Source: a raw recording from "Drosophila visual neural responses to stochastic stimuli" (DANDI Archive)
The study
The authors image the motion-detection circuit of living flies during visual stimulation and alter single cell types to ask how input timing sets the speed tuning of motion detection. T4 (light edges) and T5 (dark edges) are direction-selective; T4 receives excitation from Mi1 and Tm3 and inhibition from Mi4 and the amacrine cell CT1.

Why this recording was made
It is one of many, not chosen for what it shows, and may be uneventful. In this female, tetanus toxin blocks synaptic output from CT1; T4 and T5 carry GCaMP6f, brighter as calcium rises. Two-photon, 930 nm, optic lobe. Left: fluorescence, fixed contrast. Right: dF/F against each pixel's 25th percentile in this clip, -37.5% (black) to +593.2% (white), dim pixels damped. Clip 0 to 59.69 s, 195 frames, 4 raw frames averaged in each (about 0.31 s), raw frames 1-780 of 12762; times assume 13 Hz (the series header says 3 Hz). 1 px smoothing, enlarged 2x. Stored frames seem already motion-corrected: black margins and jumps can be artefacts; 12 raw frames were moved back. Uniform flicker or horizontal stripes are probably stray stimulus light. Scale, stimulus and its times, orientation and the identity of individual structures are not given.
Question for this clip: does fluorescence in the labelled T4/T5 cells change during this minute, and if so where, when and how, as distinct from movement or stray light?

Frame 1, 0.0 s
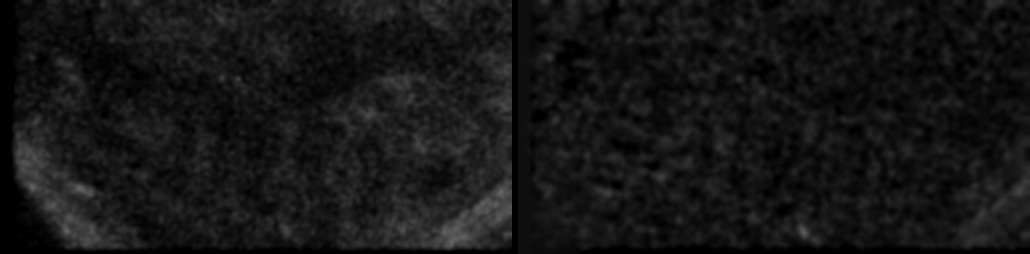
T4 and T5 neurons compute the direction of visual motion. In other work, T4 dendrites sample medulla columns and T5 dendrites sample the lobula, while both send axons to four lobula plate layers, each preferring one direction. T4 compares Mi1 and Tm3 excitation with offset inhibition from Mi4 and CT1, so the relative timing of these inputs helps set which direction and speed drive it best. CT1 is a single wide-field neuron per side whose terminals act largely independently in each column and also inhibit T5. Here tetanus toxin, which cleaves synaptobrevin, should silence CT1's vesicle release while leaving Mi4 intact, so the recording asks how T4 and T5 respond without that inhibition.

At the start, the labelled neurites appear to be near resting calcium. GCaMP6f is dim across most of the neuropil, with a faint patch of stronger signal on one side and brighter bands at two lower margins; these could reflect denser labelling, or tissue background, rather than activity. dF/F is mostly low, grainy noise. One small spot at the lower edge and one marginal band are slightly raised, but a single frame cannot separate calcium from movement or noise. I cannot tell which neuropil or layer this is, or whether a stimulus is on.

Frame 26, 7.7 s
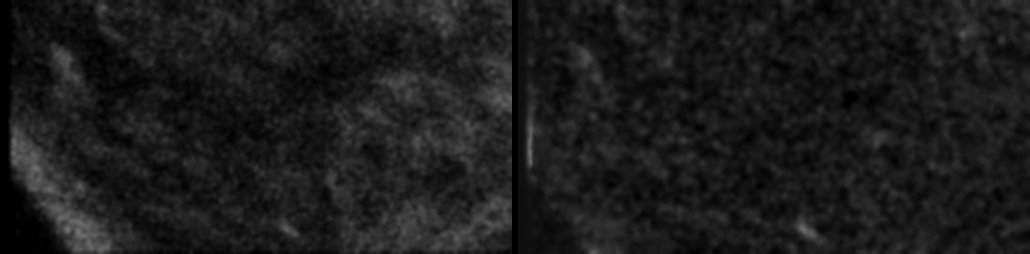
The T4/T5 population as a whole stays near baseline calcium, and only a few small structures change. A short, elongated profile near the side margin brightens from about 0.6 s, fluctuates at two to three times its resting level until about 7 s and has mostly faded by 7.7 s. Beside it, a thin neurite-like strand stands out best at 7.1 s, when that profile is already weaker. The small spot at the lower edge flickers and is clear again at 7.7 s.

A slow local calcium rise in a few neurites is the likelier reading: the profile loses most of its signal while the resting texture elsewhere stays the same and the tissue edge keeps its place. A small focus change confined to that corner cannot be excluded. The second lower marginal band, bright at 0 s, has weakened, so its raised dF/F in my first note was probably displacement. From 7.4 s the tissue along the main margin becomes about a quarter brighter. The streak at the side edge comes and goes with the frame border and is a registration artefact. No broad, synchronous response appears, so this interval cannot show what losing CT1 output does.

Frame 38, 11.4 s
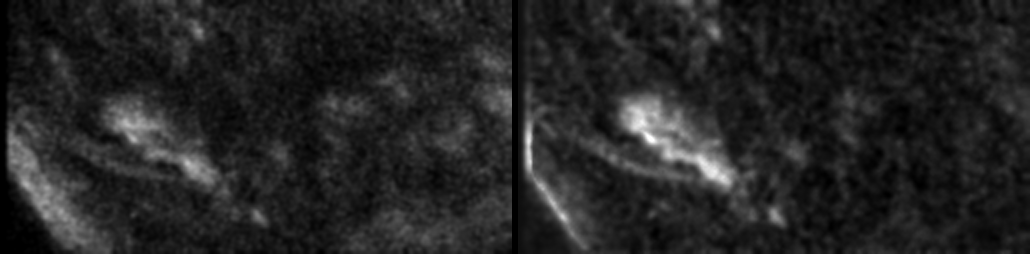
A group of T4/T5 processes now shows a strong calcium rise, the first convincing one in this clip. Their neuropil is still near baseline at 9.5 s, but by 9.8 s a compact patch is already several-fold above rest. The signal then extends inward: by 10.8 s that patch has largely faded, while a thin strand beside it and the neuropil at its far end are bright. From 11.1 s the patch returns, and at 11.4 s it is longer and again several-fold above baseline, while the strand has weakened.

Movement adds little. The tissue is displaced slightly within the plane, which draws thin dF/F lines along its border, but the resting texture of the far neuropil stays as recognisable as before, so neither that shift nor a large focus change explains a patch that appears, fades and returns. Stray light would have raised the whole field.

Neighbouring processes peaking at different times would fit subsets with different direction preferences, perhaps in adjacent lobula plate layers, driven by a changing stimulus. That is a guess. If so, T4/T5 still respond with CT1 output blocked, but without a control their tuning cannot be judged.

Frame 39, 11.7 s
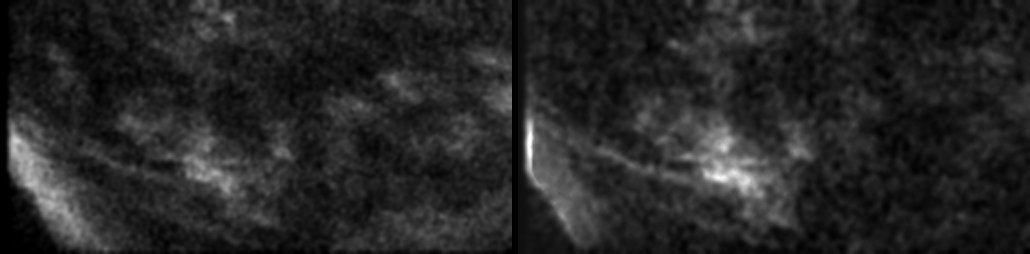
The T4/T5 calcium rise persists, but it has moved along the neuropil within one averaged frame. The end of the patch nearest the tissue margin falls to about a third of its signal, while the far end stays several-fold above baseline, now broken into clumps with fainter signal spreading beside them. The neighbouring strand remains visible along much the same course.

Activity is probably passing from one group of processes to the next as the stimulus changes. The fall is quick but within reach of the indicator: GCaMP6f transients in hippocampal dendrites halve in roughly 0.3 s [PMC5138832], and the same patch already lost as much between 10.5 and 10.8 s. The resting texture of the far neuropil is unchanged and the residual shift is only a pixel or two, so no large focus change is evident, although a small local one could contribute to the clumped appearance.

The tissue along the main margin also brightens now, most toward its upper end. Since it does so with the neuropil, it may hold fibres or cell bodies of the active cells, but that is a guess.

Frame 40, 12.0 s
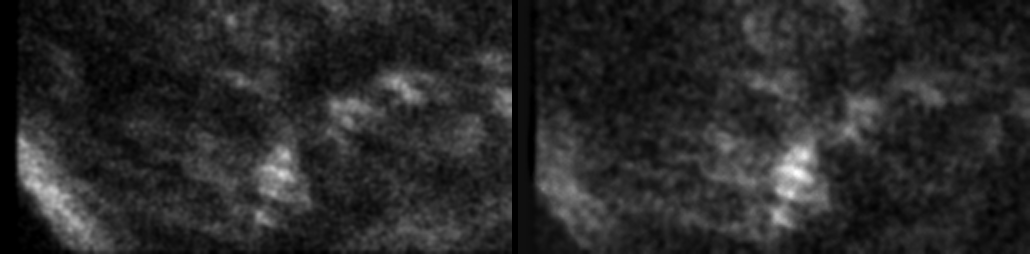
The calcium signal in T4/T5 processes has moved on to a neighbouring group farther from the tissue margin. The clumps that were several-fold above baseline at 11.7 s, and their strand, are now only faintly raised, while a compact cluster beyond them is brightest. A weak spot already lay near that cluster's site, and profiles farther along also brighten close to where they were faintly visible.

The marginal tissue shifts only slightly, far less than the peak does, so in-plane movement cannot carry the signal there. Since 11.4 s the peak has progressed away from the margin, as expected if an edge sweeps across the retinotopic map and recruits successive columns, though the stimulus is unknown.

The registration border jumps here, but the resting texture of the far neuropil returns to within about two pixels of its usual place and matches as well as before, so a focus change is not needed. The marginal tissue is about 2.3 times its earlier level, and its lower part now peaks after its upper part peaked at 11.7 s. That ordered brightening is what active fibres or cell bodies would give, and not what a general focus change would. CT1's role cannot be judged.

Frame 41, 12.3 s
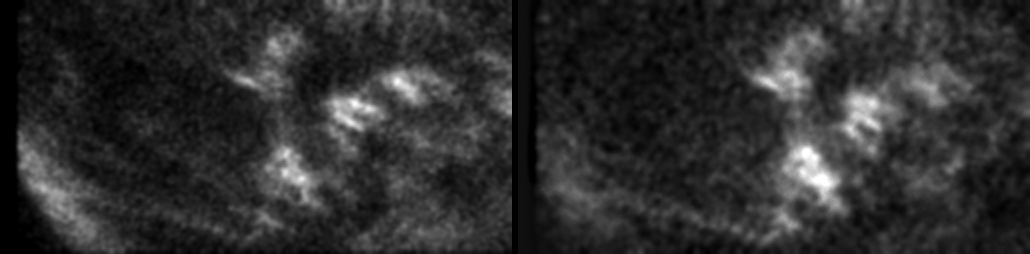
Calcium is now high in several separate groups of T4/T5 processes at once. The cluster that peaked at 12.0 s stays several-fold above baseline, with its brightest part slightly farther from the margin. Two groups beyond it brighten strongly, one at an already visible site and one around a faint streak, where a new lobe appears. A still farther group rises only modestly in dF/F. The gaps between them stay dark, which argues against stray light.

The clusters brighten largely in place and by different amounts, so in-plane movement cannot explain them. A faint strand now runs along the lower border from the marginal tissue to the foot of the bright cluster. It lies beyond the strand seen at 10.8 s and appears as that cluster is active, so it is probably the neurite bundle serving it. The marginal tissue is already dimming.

Recruitment of several retinotopic columns or layers by a moving or multi-edged stimulus is plausible, but a guess. Activity as a whole keeps shifting away from the margin, yet my picture of one compact advancing peak now looks too simple, because one group persists while others join across the direction of travel.

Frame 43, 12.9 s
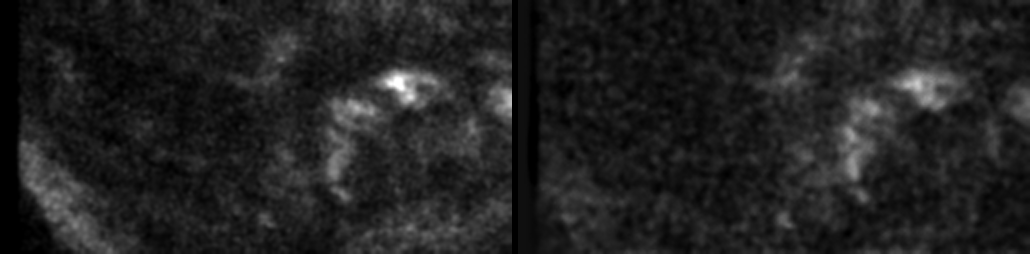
Calcium peaks along a continuous band of T4/T5 processes, then falls within about 0.3 s. By 12.6 s the cluster that dominated at 12.3 s has dropped to a few faint spots, while the neighbouring processes farther from the margin light up as a beaded, curved chain joining two of the earlier groups. By 12.9 s the chain has dimmed in place, its far end stays brightest, and the streak-and-lobe group has nearly faded. A profile at the far side edge, raised by 12.6 s, persists.

The marginal tissue barely changes from 12.6 to 12.9 s, so this decline is probably largely real calcium decay, which GCaMP6f can follow at this speed. The sharper texture at 12.6 s may reflect a small focus change.

The activity keeps shifting away from the margin, which restores some weight to the sweep across retinotopic columns that I doubted last time. The beads could be axon terminals within one layer, but that is a guess.

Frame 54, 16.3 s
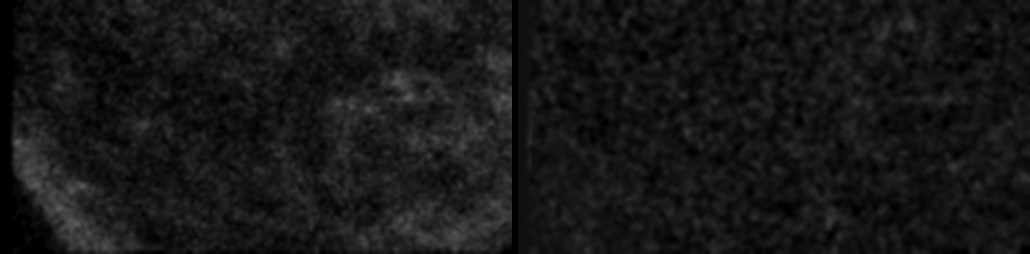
The T4/T5 processes are now clearing their calcium and returning to baseline, with no new group recruited. The arm of the chain nearer the margin falls first and is mostly gone by 13.5 s, while the far cluster is still near its peak. That cluster then loses about half its signal each second: it is clearly lower by 14.2 s, only slightly raised at 14.8 s and near the dF/F noise by 16.3 s. The profile at the far side edge fades over a similar period.

The cluster dims in place and keeps its shape while the marginal tissue persists, so this is probably real decay: weakening synaptic drive, then calcium extrusion and buffering, blurred by GCaMP6f kinetics. Its outline in raw fluorescence at 15.7 s is still roughly half again as bright as at the end of the decay, so some residual calcium remains there. The near processes cleared within about a second, so clearance differs between sites.

Processes farther from the margin quiet last, which fits a stimulus crossing the retinotopic map, though unequal drive would also do. The response ends with CT1 output presumably blocked, so CT1 release seems unnecessary for ending it; whether its loss prolongs the decay needs a control.

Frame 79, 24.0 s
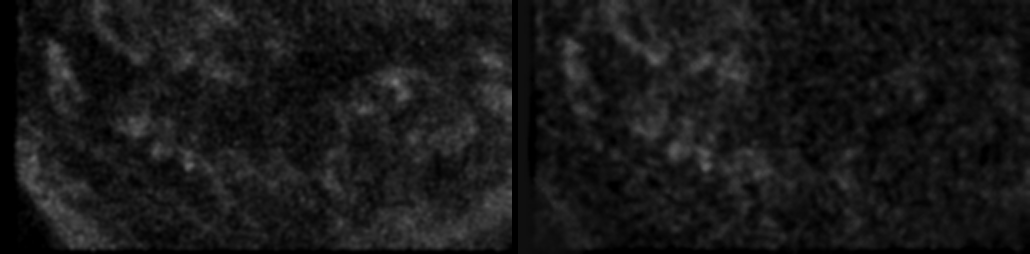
After about six seconds near baseline, T4/T5 processes show a second, weaker calcium episode, and it too moves away from the side margin. The far clusters brighten briefly in place at 17.5 s and are quiet again by 18.8 s. An elongated profile near the side margin, probably the one raised before 7.4 s, then rises from 22.5 s and peaks at about 23.4 s. A curved strand and the processes just inside it follow at 23.4 s, and a row extending inward peaks at 23.7 s at about two and a half times rest. By 24.0 s these are already weakening, and scattered patches and faint beads reach farther inward, while the far half stays low in dF/F.

That restriction argues against stray light. The tissue moves by only a pixel or two, the marginal tissue keeps its brightness and the far texture matches as well as at rest, so a focus change is unlikely to produce this ordered recruitment.

Successive onsets from the side inward within about a second fit a new edge crossing the retinotopic map, in the same direction as the strong response at 10-13 s but driving these processes less. The stimulus itself is unknown.

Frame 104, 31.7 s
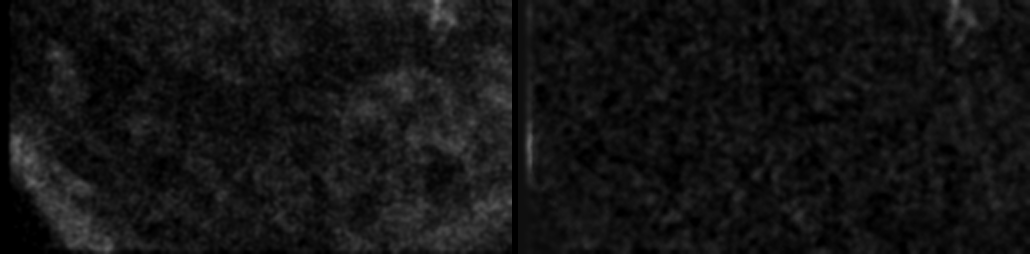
The second T4/T5 calcium episode travels weakly into the far neuropil, then settles into two local profiles. At 24.3 s a short arc on the near border of the far neuropil brightens to about twice rest and is gone by 24.9 s; the far cluster is faintly raised from 24.9 to 25.2 s, and a profile at the upper edge beyond it is up by 25.5 s. The inward row fades by 24.3 s and partly returns at 25.8 s. These steps continue the order seen since 22.8 s, from the side margin inward, and support a weak sweep across the retinotopic map, though single steps are close to the noise.

The elongated profile near the side margin does not follow that passage. It stays at about two and a half times rest until 26.2 s, with a changing outline, then falls and is near baseline by 28.0 s. Lingering or repeated input to these cells, or slow clearance, could sustain it.

The upper-edge profile stays at about twice rest through 31.7 s. It could hold sustained calcium, but being cut by the border and lasting over five seconds, it may be tissue that drifted into view. Elsewhere the population is quiet.

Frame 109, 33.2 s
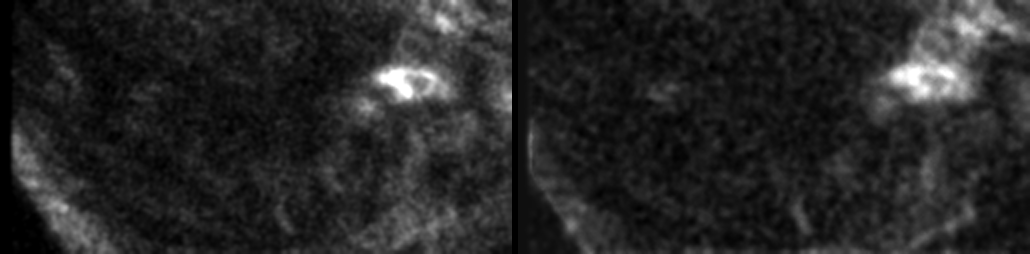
A group of T4/T5 processes on the side away from the main tissue margin launches a steep calcium rise, more intense than the second episode. The upper-edge profile fades by 32.3 s and the neuropil is quiet; its surroundings lift faintly at 32.6 s. By 32.9 s several profiles there and a patch below them are bright. By 33.2 s that patch is several-fold above baseline and has extended inward as a lobed ring around a dimmer centre.

The ring forms where resting signal was already visible, and most of the field stays dark, so stray light is unlikely. Dim dF/F lines along the tissue borders and a fine strand away from the patch show some movement, but these changes are far weaker.

Synchronous drive to neighbouring retinotopic columns is plausible, with the ring perhaps terminals around an unlabelled process. The upper-edge profile joins this rise, so calcium becomes likelier for its earlier brightness than I allowed.

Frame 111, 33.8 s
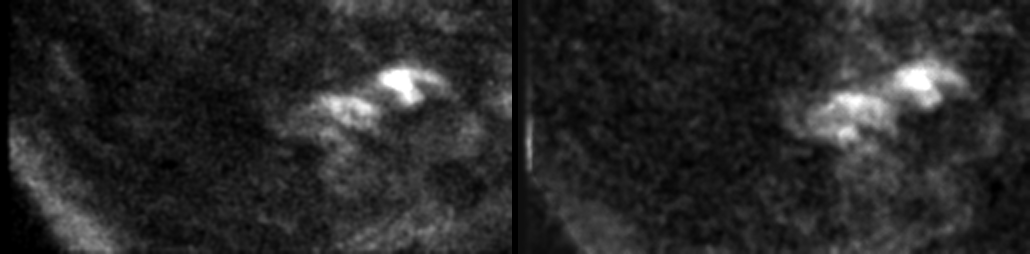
The T4/T5 calcium rise is spreading inward, toward the main tissue margin, while the processes that joined first go quiet. The upper-edge profiles dim by 33.5 s and are nearly back to their earlier level by 33.8 s. The bright patch persists in place, but its ring has opened into a hook. The faint spot beside it becomes a second group by 33.5 s, then brightens and lengthens by 33.8 s, with weaker signal reaching still farther inward.

The fine strand and lower-border dF/F line fade by 33.5 s as a small in-plane shift settles, so the ring's outline is insecure, weakening my idea of terminals around an unlabelled process. From 33.5 to 33.8 s the tissue borders barely move, making the later inward extension safer evidence for calcium.

This progression runs opposite to that at 11-13 s and through the same processes: the pattern now closely resembles the one at 13.5 s. An edge crossing the retinotopic map in the other direction would give this retracing, and other T4/T5 subtypes might then carry the signal, but both are guesses.

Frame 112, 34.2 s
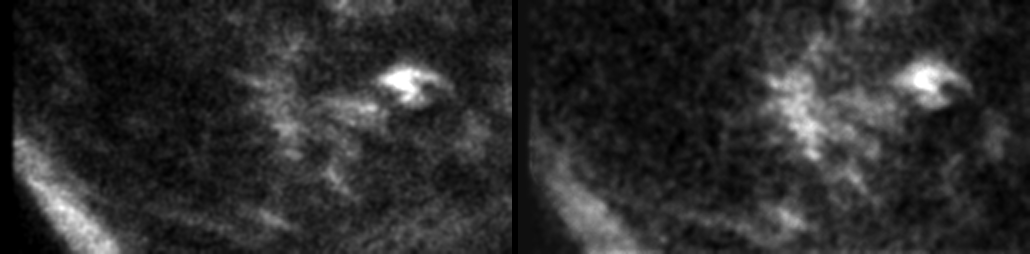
The T4/T5 calcium signal reaches still farther inward, toward the main tissue margin. The second group, several-fold above baseline at 33.8 s, loses about a third of its signal but stays clearly raised, while a ragged, branching band of processes lights up just beyond it, running across the direction of spread. The first bright patch stays nearly in place and strong.

A row of neighbouring columns recruited together by an advancing edge would produce such a crosswise band, and groups at about this distance from the margin were also active together at 12.3 s. The persistent first patch does not fit a simple passing edge, but the same site was also slow to clear after 13 s. The second group's decline is within reach of GCaMP6f.

The marginal tissue brightens sharply, first in its lower part, and a strand and spot appear along the lower border, where a strand lay at 12.3 s. The registration border shifts, but the tissue moves by only about two pixels. Their return with this stage of the response makes activity in the connected fibres likelier than exposure by a new focal plane, though a small focus change is not excluded.

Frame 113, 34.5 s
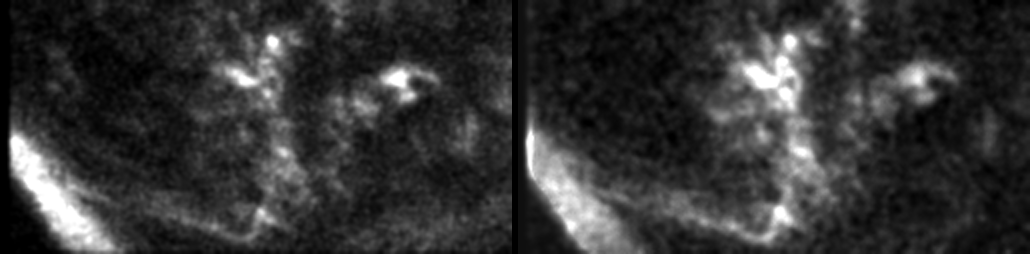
Calcium peaks in the crosswise band of T4/T5 processes, strongest at its inner upper end. The diffuse band of 34.2 s resolves into an intense elongated profile and several compact beads, with weaker signal continuing to the lower border. The first bright patch is slightly weaker and again shows a hook, and the second group is fading.

The band rises within about 0.6 s from near rest to several-fold above it, and the signal stands farther inward than at 34.2 s, so the sweep toward the margin continues. Its beads could be axonal varicosities or dendritic tips; their sharpness may partly reflect less blur within this averaged frame.

The marginal tissue also peaks, at three to four times its resting brightness, in its lower and middle parts, and a thin strand links it to the band's foot. The strand reappears along the course it took at 12.3 s, when processes at this distance were last active, and all three brighten together. The strand is therefore probably a neurite bundle of the active cells, and the marginal tissue may hold their fibres or cell bodies, though neither is identified here.

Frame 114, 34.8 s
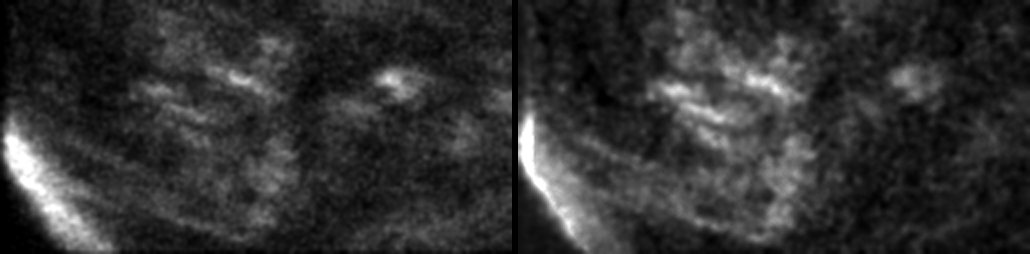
Calcium rises in T4/T5 processes still farther inward, while the intense band of 34.5 s dims by roughly 40%. Its beads give way to fainter, diffuse signal, its elongated profile thins to a weaker streak at nearly the same site, and two or three roughly parallel streaks brighten toward the main tissue margin, close to faint signal already visible there. The first patch is also weaker in dF/F.

This continues the inward progression, as an edge recruiting the next retinotopic columns would, though that is a guess. The band's loss within one averaged frame is fast but compatible with GCaMP6f. The tissue shifts by about two pixels, leaving a sharp dF/F rim at the margin, so the beads' disappearance and the streaks' crispness may be partly smearing, and their common orientation need not be anatomical.

The marginal tissue stays bright, but its peak is moving along it: the lower part is already falling while the upper part still rises. That is the reverse of the order near 12 s, as expected if its brightening follows the sweep.

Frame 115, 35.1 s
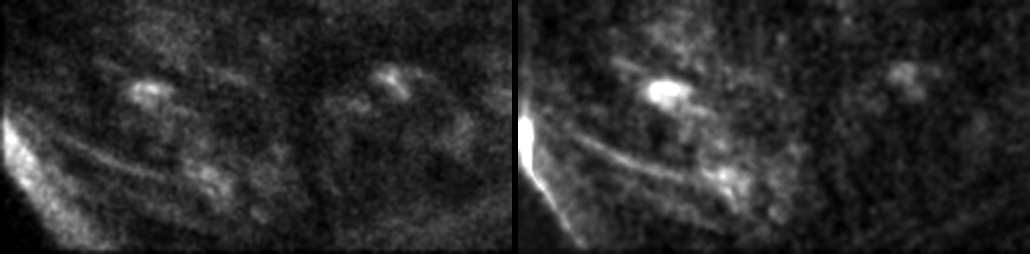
Calcium now appears concentrated in a compact group of T4/T5 processes near the inner end of the active region, toward the main tissue margin. One of the streaks of 34.8 s had already raised signal at this site, and it becomes an intense, several-fold dF/F patch while the other streaks fade to weak traces. Lower down, a smaller clumped group brightens at the end of a thin, curved strand that sharpens at the same moment. The first patch keeps similar raw brightness and remains only moderately raised in dF/F.

The inward progression since 33.2 s therefore continues, as an edge recruiting successive retinotopic columns would predict, though that remains a guess. The overlap with earlier signal makes the innermost response safer. The tissue shifts again by about two pixels with a sharp dF/F rim, so fine outlines are less secure.

This strand lies nearer the margin than the one seen at 34.5 s and resembles the strand of 10.8 s, which also ended in an active clump. Strand and clump brighten together each time, so the strand is probably a neurite bundle of the cells now active rather than one merely drifting into focus.

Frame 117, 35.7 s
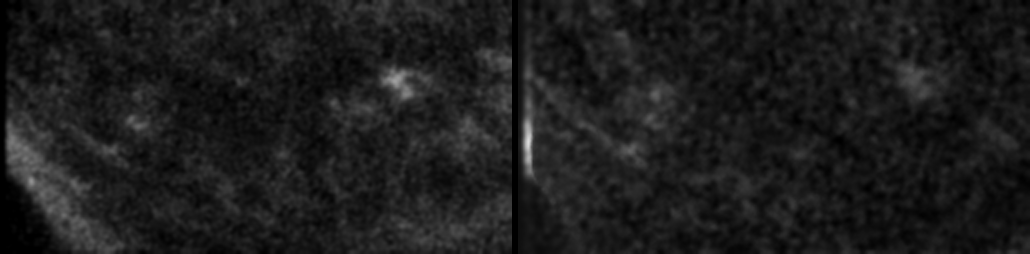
The third T4/T5 calcium episode ends within about 0.6 s along most of its path. The intense inner patch dims nearly in place by 35.4 s, showing a ring-like outline, while a short chain of profiles and a thin strand near the upper edge are briefly raised beside it, the last processes recruited on this side. By 35.7 s the patch is only slightly raised. The lower clumped group fades as fast, and the curved strand shrinks to a short remnant.

Falling synaptic drive and calcium clearance probably explain this. The patch more than halves in each averaged frame, much as processes in the same area did at 10.5-10.8 and 11.4-12.0 s, and the tissue stays in register. The marginal tissue dims with it, as it did after the first response. The first patch, by contrast, stays at about twice its resting brightness or more, so calcium there is still raised; this far site was also the slow one after 13 s.

The stop at the inner end would fit an edge leaving these columns, but that is a guess. This decline, too, occurs with CT1 output presumably blocked.

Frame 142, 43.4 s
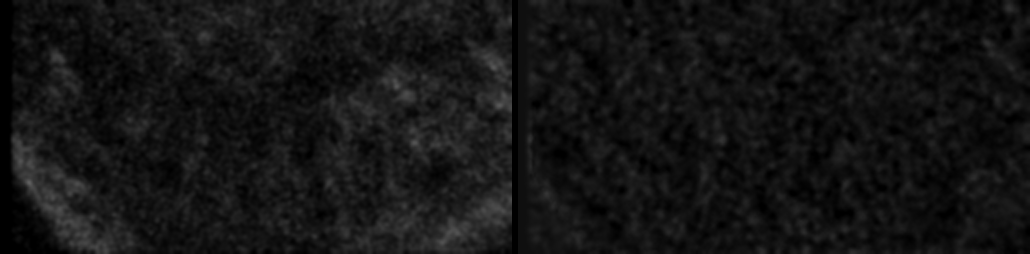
The T4/T5 processes complete their return to resting calcium, and no new group is recruited. The innermost patch and the curved strand are lost in the dF/F noise by 36.9 s. The first patch, on the side away from the main tissue margin, clears last: it is still about twice its resting level at 36.9 s, less raised at 38.2 s and at baseline by 39.4 s.

Its raw fluorescence falls over the same seconds while the marginal tissue persists, so this tail is probably residual calcium, although focus drift could contribute. Gradual extrusion or weak lingering drive would fit. The tail outlasts the inner groups recruited later, so clearance does not follow recruitment order. The same cluster also cleared over several seconds after 13 s, when it was recruited last rather than first, so slow decay seems to belong to this site rather than to its place in the sequence.

The dim neuropil outline that remains is probably resting GCaMP6f. With CT1 output presumably blocked, the population still stays quiet between episodes, with no sign of sustained runaway excitation.

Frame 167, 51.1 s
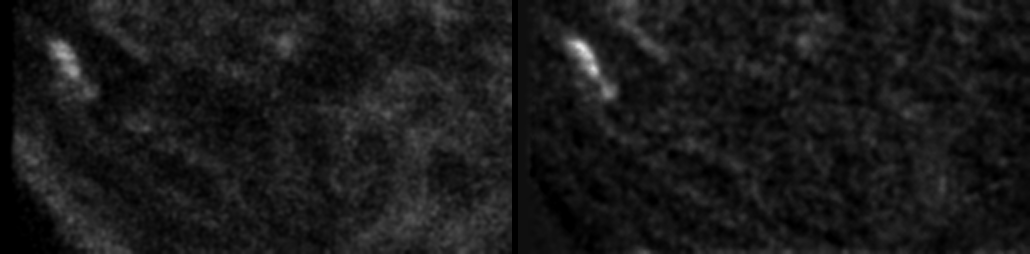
A fourth round of T4/T5 calcium activity begins after about seven seconds of rest, weaker than the third but moving the same way, from the far neuropil toward the side margin. At 46.2 s processes at the near border of the far neuropil are faintly raised, and at 46.5 s a few beads brighten between there and the margin. A patch near the upper edge follows, peaking at about twice rest at 47.1 s and gone by 47.7 s, with a faint curved strand beside it. The elongated profile near the side margin rises at 48.0 s, and the short strand next to it is brightest at 48.6 s.

The marginal tissue and far texture barely change through this sequence, so movement does not explain it. An edge crossing the retinotopic map in the direction of the 33-35 s response, but driving these processes less, would fit; that is a guess.

The profile then stays high, at about three times rest or more, from 48.9 to 51.1 s, as it also stayed raised after the sweep near 23 s. The tissue jumps between 49.5 and 50.2 s, leaving dF/F ridges across the whole field, so shapes in that interval are unreliable, but the profile is bright before and after it.

